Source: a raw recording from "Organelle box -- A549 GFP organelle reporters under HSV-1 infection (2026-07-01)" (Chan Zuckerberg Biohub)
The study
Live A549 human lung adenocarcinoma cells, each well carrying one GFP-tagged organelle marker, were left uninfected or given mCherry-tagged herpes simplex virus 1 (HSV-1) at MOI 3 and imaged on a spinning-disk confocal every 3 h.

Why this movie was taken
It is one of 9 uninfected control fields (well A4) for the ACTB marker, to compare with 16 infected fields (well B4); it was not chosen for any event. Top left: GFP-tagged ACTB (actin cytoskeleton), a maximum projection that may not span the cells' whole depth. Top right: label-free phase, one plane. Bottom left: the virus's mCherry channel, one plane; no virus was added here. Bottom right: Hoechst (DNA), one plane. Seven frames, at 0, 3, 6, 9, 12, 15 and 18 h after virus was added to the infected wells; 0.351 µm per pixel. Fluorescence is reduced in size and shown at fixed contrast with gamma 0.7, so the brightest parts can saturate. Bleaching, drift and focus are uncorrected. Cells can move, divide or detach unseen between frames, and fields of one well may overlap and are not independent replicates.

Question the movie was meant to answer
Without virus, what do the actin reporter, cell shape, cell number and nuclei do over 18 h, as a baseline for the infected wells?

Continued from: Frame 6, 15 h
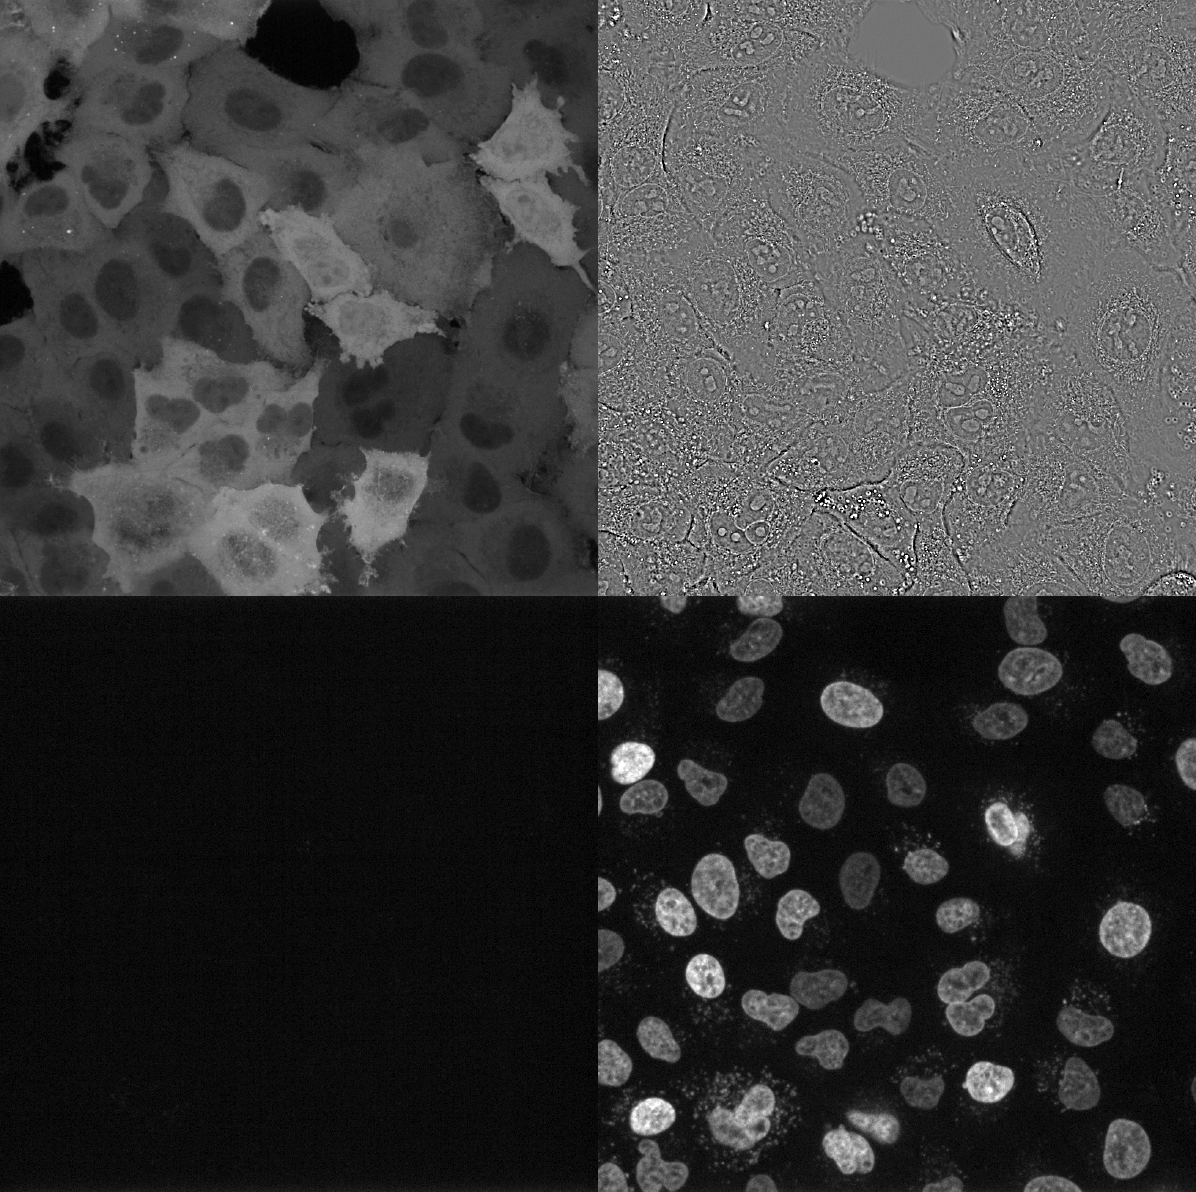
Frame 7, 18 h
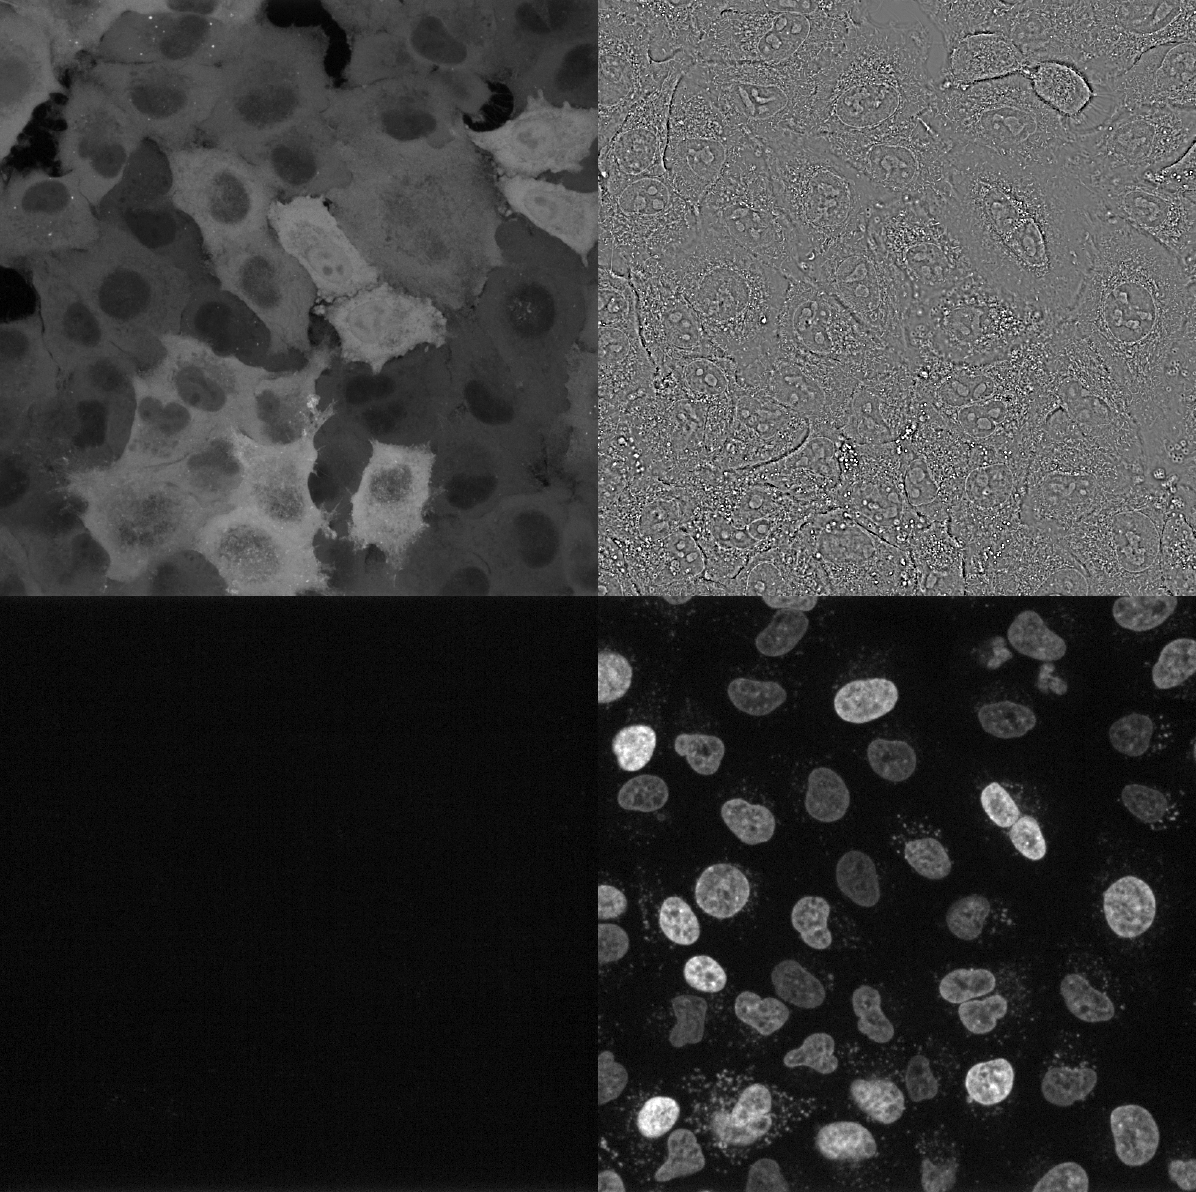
An uninfected cell is finishing division near the upper gap, and this is the clearest mitosis in the series. A large oval nucleus of about 300 µm² has been replaced by two small, irregular Hoechst clumps of about 60-70 µm², 21 µm apart, each inside a compact, refractile cell. Phase shows a thin connection between the two, probably an intercellular bridge awaiting abscission. The clumped chromatin suggests late telophase or earliest G1. A small gap crossed by fine actin-containing fibres has opened beside one daughter, probably as the cell rounded and pulled away from its neighbours.

Elsewhere, recent daughters are recovering. The central GFP-ACTB-rich pair has less spiky outlines, and the two nuclei at the lower edge are larger and smoother, with a cell border between them. The two nuclei from the cell that rounded at 9 h are now about 30 µm apart. Such steady separation fits completed cytokinesis and migrating daughters, even though their low-GFP border is hard to see. In the central binucleate cell the two nuclei again lie end to end in one plane.

Cells have squeezed the upper gap to a narrow channel and cover about 98% of the field. Roughly fifty-five nuclei now occupy it, through division and probably some immigration, with mCherry still dark. The baseline is therefore a proliferating, crowding sheet in which rounding is mostly transient.

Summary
A549 cells close open space by coupling actin-driven spreading to division. Filament assembly pushes margins outward, myosin pulls on bundles and junctions, and a dividing cell rounds before respreading. GFP-ACTB reports total actin, much of it probably soluble, so edges and cell outlines are more informative than overall brightness.

From 0 to 6 h, crawling dominated, and cell cover rose from about 60 to 80% of the field. Cells closed the small lower gap, whose concave rim was rich in actin, and a narrow bright cell flattened. The first probable daughters appeared at 6 h, and more followed at each later time, about twelve probable divisions in all. A ruffled cell at 6 h had rounded on retraction fibres by 9 h, and by 12 h two nuclei lay in its place, which then moved steadily apart. GFP-rich cells had given compact, spiky daughters by 15 h, whose outlines then smoothed. At 18 h a telophase or early-G1 pair lay beside the nearly closed upper gap. By then cover was about 98%, a nearly continuous sheet.

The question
The movie answers this partly: clearly in direction for this field, but without well-to-well variation. Without virus, GFP-ACTB stayed mainly diffuse, with changing edge ruffles, spikes and bundles (0, 6, 9 h). Cells became crowded; rounding occurred but was mostly transient (9, 18 h). Nuclei rose from about thirty to about fifty-five, edge fragments included, through division and probably some immigration (0 versus 18 h). Most stayed smooth or lobed, with mitotic and fragmented exceptions. mCherry stayed dark. Mean GFP within cells fell by about a fifth and median nuclear Hoechst by about half, from bleaching, dye loss, dilution or changing cell composition, so dimming alone is not an infection effect. Two other fields of this well also filled, to 97% or more. In two infected fields cover instead fell below half by 9 h, many cells stayed compact and Hoechst later outlined the nuclear rim, in line with the chromatin marginalisation known for HSV-1 (PMC5378911). Sampling every 3 h and unseen losses limit the counts.

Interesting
1. A lower-edge nucleus carried round bodies from 3 h and was ringed by them at 12 h, yet two nuclei separated by a cell border replaced it at 15 h and were smoother at 18 h. A micronucleated cell may have divided and reincorporated its fragments, which in etoposide-treated HeLa cells is a minority fate (PMC7502055). Confidence is moderate; lamin and H2B imaging every few minutes would test it.

2. The central binucleate cell did not visibly divide in 18 h. Its GFP outline broadened while phase drew a refractile contour around both nuclei and one left the focal plane (9 to 15 h). Its nuclei ended smaller than at 0 h, and brighter than their neighbours only because most others dimmed more. This could be a non-cycling binucleate cell with a thickened centre, or a second cell lying on or inside it. Confidence is low; membrane-labelled z-stacks and a FUCCI cell-cycle reporter would distinguish these.

3. A pair of lobed nuclei stayed pressed together in one low-GFP outline from 0 to 18 h, while the daughters of the cell that rounded at 9 h separated from about 12 to 30 µm in 6 h. Lasting contact therefore marks a probable binucleate cell better than a single close pair does. Confidence is moderate; membrane labelling would confirm it.

